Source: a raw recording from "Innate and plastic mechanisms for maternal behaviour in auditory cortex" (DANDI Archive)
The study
The authors image calcium in excitatory or inhibitory neurons of the auditory cortex of female mice while playing pure tones, recorded pup distress calls, or calls morphed to be faster or slower. They ask how much of the cortex's sensitivity to pup calls is innate, and how experience with pups and oxytocin shape it.

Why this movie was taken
It is one of many recordings, not chosen for what it shows. NV84 (C57BL/6) is a pup-naive virgin never co-housed with pups, a control for hearing calls under the microscope on three consecutive days; this is day 1. Half-octave-spaced pure tones were played, but sound times are not stored, so no change can be tied to a particular tone. One grey panel shows in vivo two-photon imaging of a calcium indicator in excitatory neurons; a cell brightens as calcium rises with firing. The indicator is not named. The clip runs 0-59.14 s (232 frames, about 0.26 s apart; raw frames 267-500 of 1092). It is a centred running mean of 3 frames (0.8 s), which blurs fast changes, lightly smoothed, enlarged 1.5-fold, with fixed contrast. Motion and bleaching are uncorrected. Scale is not recorded; the picture may be rotated or mirrored.

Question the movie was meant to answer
Do any cells change brightness during the tone session, which ones, when and for how long, and does the field itself move or shift in focus?

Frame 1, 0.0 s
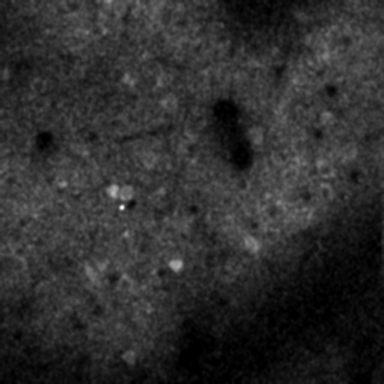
This is the auditory cortex of a living mouse, where excitatory neurons carry a calcium indicator. When such a neuron fires, voltage-gated channels admit calcium and the indicator brightens within a fraction of a second; it then dims over roughly a second or more as pumps clear the calcium. In mouse auditory cortex generally, many neurons prefer certain tone frequencies, neighbours often differ in tuning, and inhibition keeps responses sparse. The session probes which cells respond to pure tones in a female without pup experience, a baseline for judging how hearing pup calls or living with pups changes the cortex.

At this moment most neurons are barely brighter than the neuropil, the mesh of dendrites and axons whose indicator gives the diffuse glow, consistent with little firing. A few somata stand out: a touching pair, a compact cell nearby and one beside the large shadow. They may be active, or may simply hold more indicator; their filled look, without a dark nucleus, makes the second plausible, and one frame cannot decide. The tiny intense spot beside the pair is too small for a soma. Blood vessels, which lack indicator, probably form the dark round and elongated gaps, and larger surface vessels probably cast the broad shadows.

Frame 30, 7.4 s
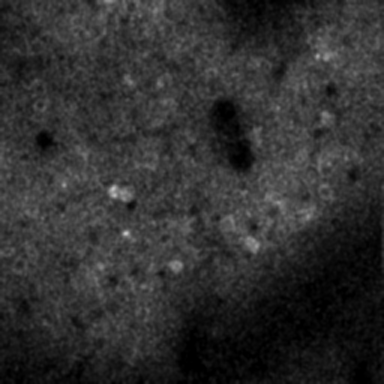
Individual excitatory neurons are firing in brief, separate episodes while most of the population stays quiet. Near the upper shadow, a compact structure flared by 1.3 s with short extensions, and a thin streak nearby lit with it; both had largely faded by 2.6 s. This is probably a burst that raised calcium in a soma or large dendrite and perhaps in a neighbouring process, then cleared by pumping.

The compact soma below the touching pair was bright at the start, dim from 1.3 to 3.6 s, strong at 4.9 and 6.1 s, and dim again by 7.4 s. That supports repeated firing over static indicator alone. The left cell of the pair rose more modestly around 4.9 s.

The vessels hold their positions, so there is little sideways drift. The thin capillary is fainter at 7.4 s and a soma at the lower edge has disappeared, so a slight focus shift may contribute to the smaller changes. None can be assigned to a tone.

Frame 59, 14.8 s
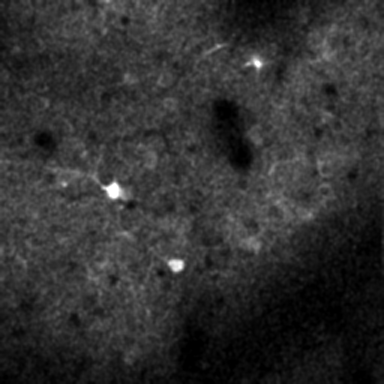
At least three separate sites reach high calcium together at 14.8 s, after several seconds of sparse, individual firing. The left cell of the touching pair fired modestly around 8.7 s and settled by 11.3 s. Between 13.6 and 14.8 s it brightened to display saturation, along with a branching dendrite. Its partner barely changed, which argues against a focus shift and shows how independently neighbours can fire. Calcium in the dendrite probably entered as spikes travelled back from the soma, perhaps with synaptic input adding to it.

The compact soma rose at 12.3 s, dimmed, and is now brighter still. The structure near the upper shadow flared again with the same streak, so the two probably belong to one neuron or share input. A ring-shaped neuron, its nucleus dark, lit only at 8.7 s and was gone by 10.0 s.

The coincidence suggests a shared drive, whether a tone or spontaneous cortical activity, but one overlap could be chance. Vessels hold position; slight focus changes may explain fainter differences elsewhere.

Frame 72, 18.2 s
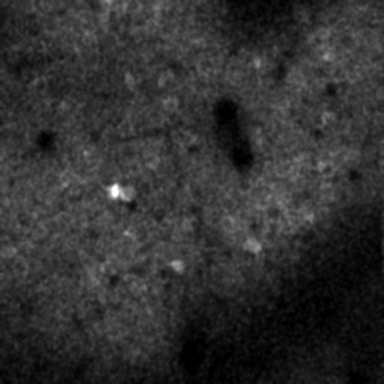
The shared episode is ending, and each neuron clears its calcium at its own pace. The left cell of the pair peaked around 15.4 s, when its branching dendrite was brightest. By 15.9 s only a stub near the soma remained lit, and by 16.4 s that had nearly gone. The soma stayed saturated to about 17.2 s and is still bright, though its glow is shrinking. Thin dendrites have much membrane for little volume, so pumps probably empty them sooner; continued firing could also sustain the soma, and saturation hides its early decline. A slight focus change could have hastened the dendrite's disappearance, but the capillary changes little over this step.

The upper structure and its streak faded together, mostly by about 16.4 s, again suggesting a link. The compact soma held its calcium to 16.1 s, then fell sharply by 17.2 s, probably because its firing stopped later. As the others faded, a small spot between the pair and the compact soma brightened briefly, peaking near 16.1 s, so one more site fired late in the episode. The pair's right cell stayed dim. Vessels moved only slightly.

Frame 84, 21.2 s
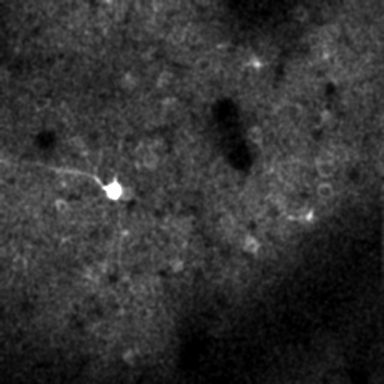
The left cell of the pair is firing again before its calcium has returned to baseline, and other sites join it. Its soma strengthens from about 19.5 s, and by 21.2 s it is saturated, with a long dendrite lit far from the cell body and fainter processes on other sides. This reach suggests a strong burst whose spikes spread back into the dendrites.

The upper structure begins another flare by 21.2 s. A site with a short process beside the large lower shadow also brightens from 21.0 s; it had lit more weakly around 6.5 s. The compact soma stays dim, so the active group is not fixed. A small wedge-shaped structure below the pair lit alone around 19.2 s and had nearly gone by 20.2 s.

The capillary is faint at 21.2 s, but it was at least as faint around 9 s with no dendrite lit, so it is weak evidence for a focus change. The field slipped sideways by under a tenth of a soma's width at 20.0 s and had returned before the dendrite lit. Focus may still help thin processes appear, since a shift of a few microns hides small structures far more than somata (PMC7318612), but calcium entry explains this episode better.

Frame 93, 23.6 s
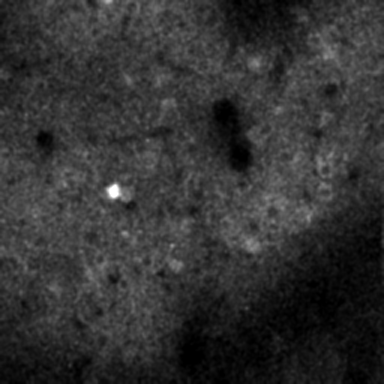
The second shared episode ends over about two seconds, each structure dimming at its own rate. The left cell's long dendrite is bright at 21.5 s, halved by 21.8 s and nearly gone by 22.0 s, apart from a stub that fades by 22.5 s. The site beside the lower shadow loses its signal by about 22.3 s. The upper structure, brightest near 21.8 s, falls more slowly to a faint round body, and its streak declines with it. The small ring-shaped neuron left of the pair dims gradually to about 23 s.

This staggered order fits calcium clearance better than a single jump of the tissue. The dendrite took about as long to fade after the 15.4 s peak, and vessels barely move here. Thin dendrites have more membrane for their volume, which affects calcium decay (PMC4107854), so pumps may empty them first. A small depth change could still add to their loss.

The left soma stays saturated while its glow shrinks through 23.6 s, as expected of slow clearance or continued firing. The compact soma makes a small, late rise near 21.8-22.0 s and falls back. No new cell becomes strongly active.

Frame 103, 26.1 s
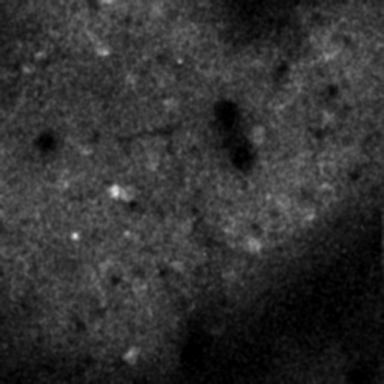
The left cell of the pair clears most of its remaining calcium and is returning towards rest. Its soma falls from saturation at 23.6 s to only modestly above its partner by 26.1 s, mostly by 24.8 s, while the partner stays nearly steady. With no dendrites relit, this fits extrusion and buffering after firing has stopped, as inferred earlier.

Several small sites elsewhere light in turn. A soma-like patch near the lower left brightens between 23.6 and 25.1 s. A point-like structure below and left of the pair, absent at 24.8 s, is intense at 25.3 to 25.9 s and already dimmer at 26.1 s. It is too small for a soma and is probably a dendrite of an active neuron crossing the plane end-on, or perhaps a bouton or spine. The soma at the lower edge, only faint around 15 and 22 s, grows clearly brighter from 24.8 s, and a small structure far above the pair peaks by 26.1 s.

Their peaks are spread over about two seconds, so they do not share one burst. The tissue begins to slide sideways from about 24 s, so changing focus could contribute to these appearances, least of all to the intense point.

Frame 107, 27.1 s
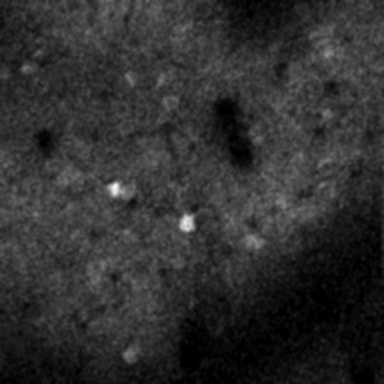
A neuron lying between the touching pair and the lower shadow begins a strong burst. Its soma is indistinct at 26.4 s, at most a faint patch at 26.6 s, clear at 26.9 s and near saturation by 27.1 s. This fits calcium entering through voltage-gated channels during a run of spikes; averaging across frames makes the onset look more gradual than it was. It is a different neuron from the compact soma, which lies about three soma widths away and stays dim, and this is its first burst so far. No dendrite is visibly lit.

The tissue is shifting again: by 27.1 s vessels have moved by about a tenth of a soma's width, the capillary blurs, the tiny spot and streak in the upper part fade, and small ring-shaped somata nearby sharpen. Focus may therefore add to the rise, but the soma beside the lower shadow changes little, so firing is the better explanation. The left cell of the pair brightens modestly as its partner stays near rest, which could be renewed firing or the shift. The point-like structure is much dimmer by 26.6 s, through calcium clearance, loss of focus or both.

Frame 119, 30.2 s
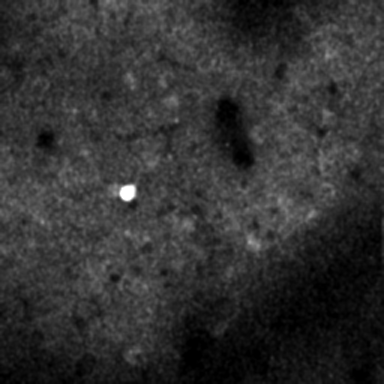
The right cell of the touching pair, quiet through both earlier shared episodes, now fires by far its strongest burst so far. Its soma goes from dim at 27.1 s to saturation by 27.6 s and stays there through 30.2 s. A faint thin process extends from it at 28.2 s and is hardly visible by 28.7 s, probably a dendrite that calcium entered during the burst. Continued firing or slow clearance from a very high peak could sustain the plateau, since saturation hides any early decline.

The neuron between the pair and the lower shadow peaks around 27.4-27.6 s, about half a second before the right cell saturates fully, then halves by 28.9 s and nearly reaches background by 30.0 s. The compact soma stays dim throughout. The left cell also dims as its neighbour stays bright, so the two touching neurons are probably driven by different inputs.

The tissue makes its largest slide so far, about a quarter of a soma's width at 27.6 s, and creeps back afterwards. Focus alone cannot explain the bursts, because other somata stay near rest and neither firing cell was ever this bright before. The animal may have moved as these neurons fired, but which came first is not shown. The lower-edge soma fades, perhaps through the shift.

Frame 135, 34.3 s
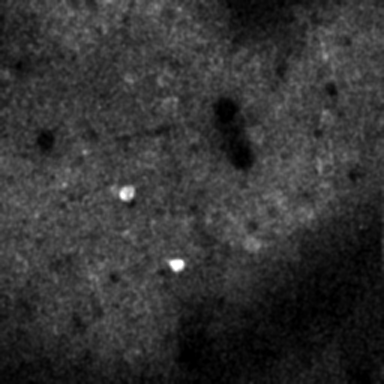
A second neuron takes over as the first recovers. The right cell of the pair dips briefly at 30.7 s, is saturated again by 31.2 s, perhaps from more spikes, then loses much of its calcium between 32.0 and 33.0 s, as expected once firing slows and pumps catch up. It brightens again to about 33.8 s before dimming, perhaps from a few more spikes or a small focus shift. A darker centre now shows, probably the nucleus, so its earlier filled look partly reflected saturation and does not imply unusually high indicator content.

The compact soma, nearly invisible at 31.5 s, fires in two steps: it is moderately bright at 32.3 and 33.0 s, then saturated by 33.5 s and still at 34.3 s. A thin process, probably a dendrite, is faintly lit at 32.3 and 33.5 s. The capillary stays visible through this stronger rise, so renewed firing explains it better than focus.

A soma with a process at the edge of the lower shadow lights briefly, brightest near 30.7 s, and largely fades by 31.5 s. The left cell of the pair stays dim throughout.

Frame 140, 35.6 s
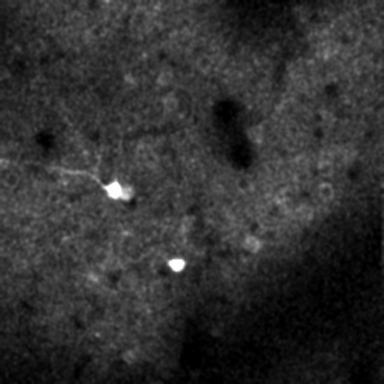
The left cell of the touching pair, quiet while its neighbours took their turns, now fires a strong burst that fills its dendrites with calcium. Its soma is dim to 34.8 s, barely brighter at 35.1 s, bright by 35.3 s and saturated at 35.6 s. A long dendrite appears faintly at 35.3 s and by 35.6 s is lit far from the soma, with thinner branches beside it. Soma and dendrite rise almost together, which fits spikes spreading back into the dendrites, though frame averaging hides which led.

Ring-shaped somata near the lower shadow sharpen, so the plane may have shifted slightly again. The capillary, however, stays visible and vessels hardly move, so focus alone is a poor explanation for the lit dendrite.

The right cell keeps dimming as its partner ignites, again showing independent drive. The compact soma remains saturated, through continued firing or slow clearance, so activity overlaps here without a common onset.

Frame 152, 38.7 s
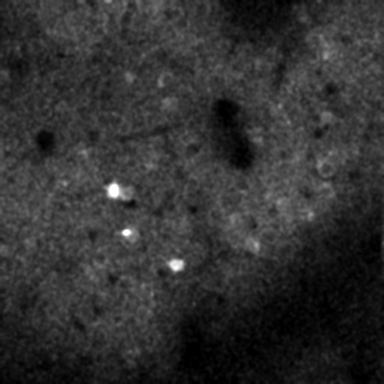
A small site fires strongly while the left cell of the pair recovers. Between the pair and the compact soma, a spot that was only faint to 38.1 s becomes intense by 38.7 s, with a dimmer rounded body against it. This is probably a spike burst in a neuron cut near its edge, the bright part being a proximal dendrite or a cap of soma. The same spot had brightened more modestly near 7.7 and 16.1 s, so it belongs to a neuron that fires repeatedly; it is separate from the wedge-shaped structure that lit at 19.2 s.

The left cell's long dendrite peaks near 35.8 s, then loses most of its calcium by 36.6 s except a stub, while the soma stays saturated and shrinks only later. The capillary was visible while the dendrite was lit, which supports faster clearance from the thin dendrite. Different ring-shaped somata are sharp by 38.7 s, however, so the plane may still be shifting.

The compact soma declines from about 36.6 s, then brightens again at 38.7 s, probably from renewed spikes. The right cell keeps dimming gradually.

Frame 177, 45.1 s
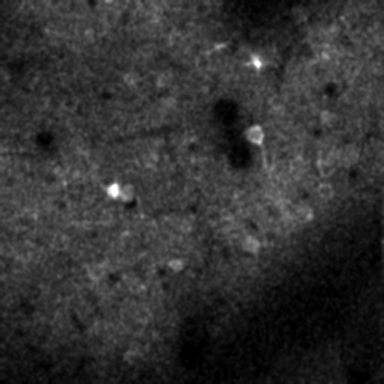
A neuron beside the elongated vessel joins the active group, firing its first clear burst. Its soma is a faint ring at 43.0 and 44.0 s, then brightens sharply by 45.1 s, with a thin process, probably a dendrite, lit along its length. The soma was already in the plane before it rose, so spiking explains this better than focus; its darker centre is probably the nucleus. The upper structure starts to flare about a third of a second earlier, again with its streak, strengthening that link; it had also flared weakly near 40.7 s.

The compact soma dims by 39.9 s, then refires to saturation by 40.2 s with a short process lit. It stays high to 43.0 s and loses most of its calcium by 44.0 s. The left cell of the pair fires separately, falling to 40.7 s, saturating by 42.0 s, dipping and rising again by 45.1 s, while its partner stays dim. The small site fades together with its rounded body by 42.0 s, supporting one neuron.

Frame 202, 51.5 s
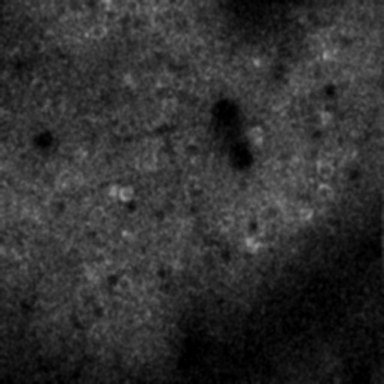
The neuron beside the elongated vessel fires twice, and the active neurons then fall back towards rest. Its soma is brightest at 45.6 s with its process lit, loses about half its signal by 46.3 s, and rises again to a second peak around 47.4-47.6 s. The soma stays outlined in the plane through the dip, so a second run of spikes explains the rebound better than focus. It then declines to a faint ring by about 50 s, as expected when firing stops and calcium is pumped out.

The upper structure fades to about 46.8 s, then flares twice more, peaking near 47.9 and 49.4 s, and outlasts the others before dimming by 51 s. Its streak rises and falls with each flare, so the two very probably belong to one neuron or share input.

The left cell of the pair declines from 45.1 s, with a small bump near 47.6 s, and ends about level with its partner, whose steady ring around a dark nucleus fits a resting soma. The compact soma was already low at 45.1 s; it bumps slightly near 47.5 s and fades into background by about 49 s. By 51.5 s the field is as quiet as at any point so far.

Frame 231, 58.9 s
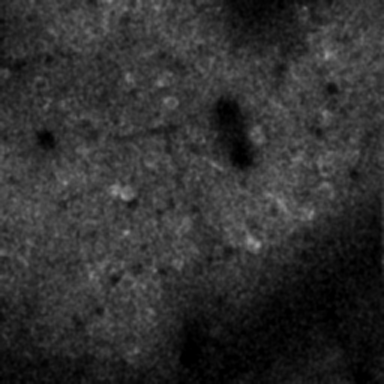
The left cell of the touching pair and the compact soma fire again, then recover at different rates, leaving the field quiet as the clip ends. The compact soma starts first, rising from about 52.0 s, and the left cell follows from about 52.5 s, while the pair's right cell barely changes. This lag of roughly a third to half a second leaves a common input possible but not established. The tissue slips sideways by under a tenth of a soma's width around 51.5 s, too little to create either signal, and both persist after it settles, supporting spiking.

The compact soma loses much of its calcium by 54.0 s and is faint by 55.3 s. The left cell peaks near 53.2 s, falls about halfway by 54.5 s, then makes a second smaller rise to 55.3 s and nears its resting level only by about 57.6 s. It probably fired again during its recovery.

At 58.4-58.9 s a thin process near the elongated vessel and a ring-shaped soma above the capillary become clearer. With no bright soma beside them and the capillary also sharper, a small focus shift is as likely as firing. Across the clip, the same few neurons have supplied most of the large calcium rises.

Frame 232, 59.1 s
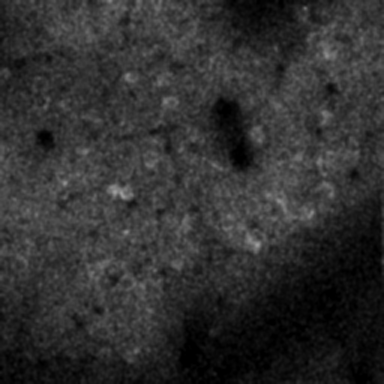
The neurons stay near rest in this last quarter second, and no new burst is evident. The left cell of the touching pair is slightly brighter while its partner hardly changes. This could be the first calcium from a few spikes, but the change is no larger than its ordinary frame-to-frame wavering at rest, and the clip ends before it can develop.

The capillary remains about as distinct as at 58.9 s, and the thin process near the elongated vessel is still visible, only marginally fainter. Ring-shaped somata above the capillary sharpen or soften slightly around their dark nuclei, as a small change of plane would produce. One frame step therefore adds nothing that separates firing from focus for the process that appeared at 58.4-58.9 s. The compact soma remains quiet, so neither of the neurons that fired most often is in a clear burst at the end.

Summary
Excitatory neurons in this auditory cortex stay mostly near rest, while a few fire strong bursts. Spikes admit calcium, which brightens the indicator; buffering and pumps then return each cell towards baseline over seconds. The left cell of a touching pair burst repeatedly: it saturated around 14.8-17 and 20.7-23.6 s, again from 35.6 s and at 42.0 s, and peaked at 53.2 s. In several bursts its dendrites lit too, probably as spikes spread back into them. Its partner had one large burst, saturated from 27.6 to about 32 s with a brief dip. The compact soma fired in several episodes, including 6, 15, 33.5, 40.2 and 53 s. A separate neuron between the pair and the lower shadow fired once, at 27 s. A small site was brightest at 38.7 s, and a neuron beside the elongated vessel fired twice, at 45.6 and 47.5 s. An upper structure and its streak flared together repeatedly. Several sites were bright together at 14.8 and 21.2 s. By 57.6-59.1 s the main neurons were near rest.

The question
The movie answers this partly. Cells clearly change brightness: the left cell (21.2 s against 59.1 s), its partner (30.2 s), and the compact soma and small site (38.7 s). Single rises typically last about two to six seconds, and repeated firing merges some into longer runs; saturation and averaging blur peaks and onsets. The field does move: vessels slide by about a quarter of a soma's width at 27.6 s and creep back over several seconds, with smaller slips near 3.8, 20 and 26 s, but there is little lasting drift. The capillary and ring-shaped somata vary in sharpness, so small focus shifts are likely, though their depth cannot be measured. That leaves many faint changes ambiguous. Because sound times are missing, the movie cannot show whether any burst was evoked by a tone or was spontaneous.

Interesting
1. The touching neurons burst at different times: at 21.2 s only the left is saturated, at 30.2 s only the right. They probably receive different inputs or differ in tuning. Confidence is high for the separate bursts, low for the cause. Repeated tones with recorded times would test tuning.

2. The left cell's bursts sometimes light a long dendrite (15.4, 21.2, 35.8 s) that fades within about 0.5 to 0.8 s, well before the soma. Thin dendrites may clear calcium faster, or spikes may reach them only in strong bursts. Confidence is moderate: the fading looks similar in all three bursts, but depth is not measured. Fast volumetric imaging with a calcium-independent structural marker would separate these.

3. The largest slide of the tissue, at 27.6 s, coincides with first strong bursts in two neurons, at about 27.0 and 27.5 s, whereas the multi-site onset at 14.5 s comes with almost no sideways movement. Movement or arousal might have driven the 27 s firing, or the coincidence may be chance. Confidence is low with one episode. Tracking running and pupil size, alongside a structural marker, with and without sound, would distinguish these.

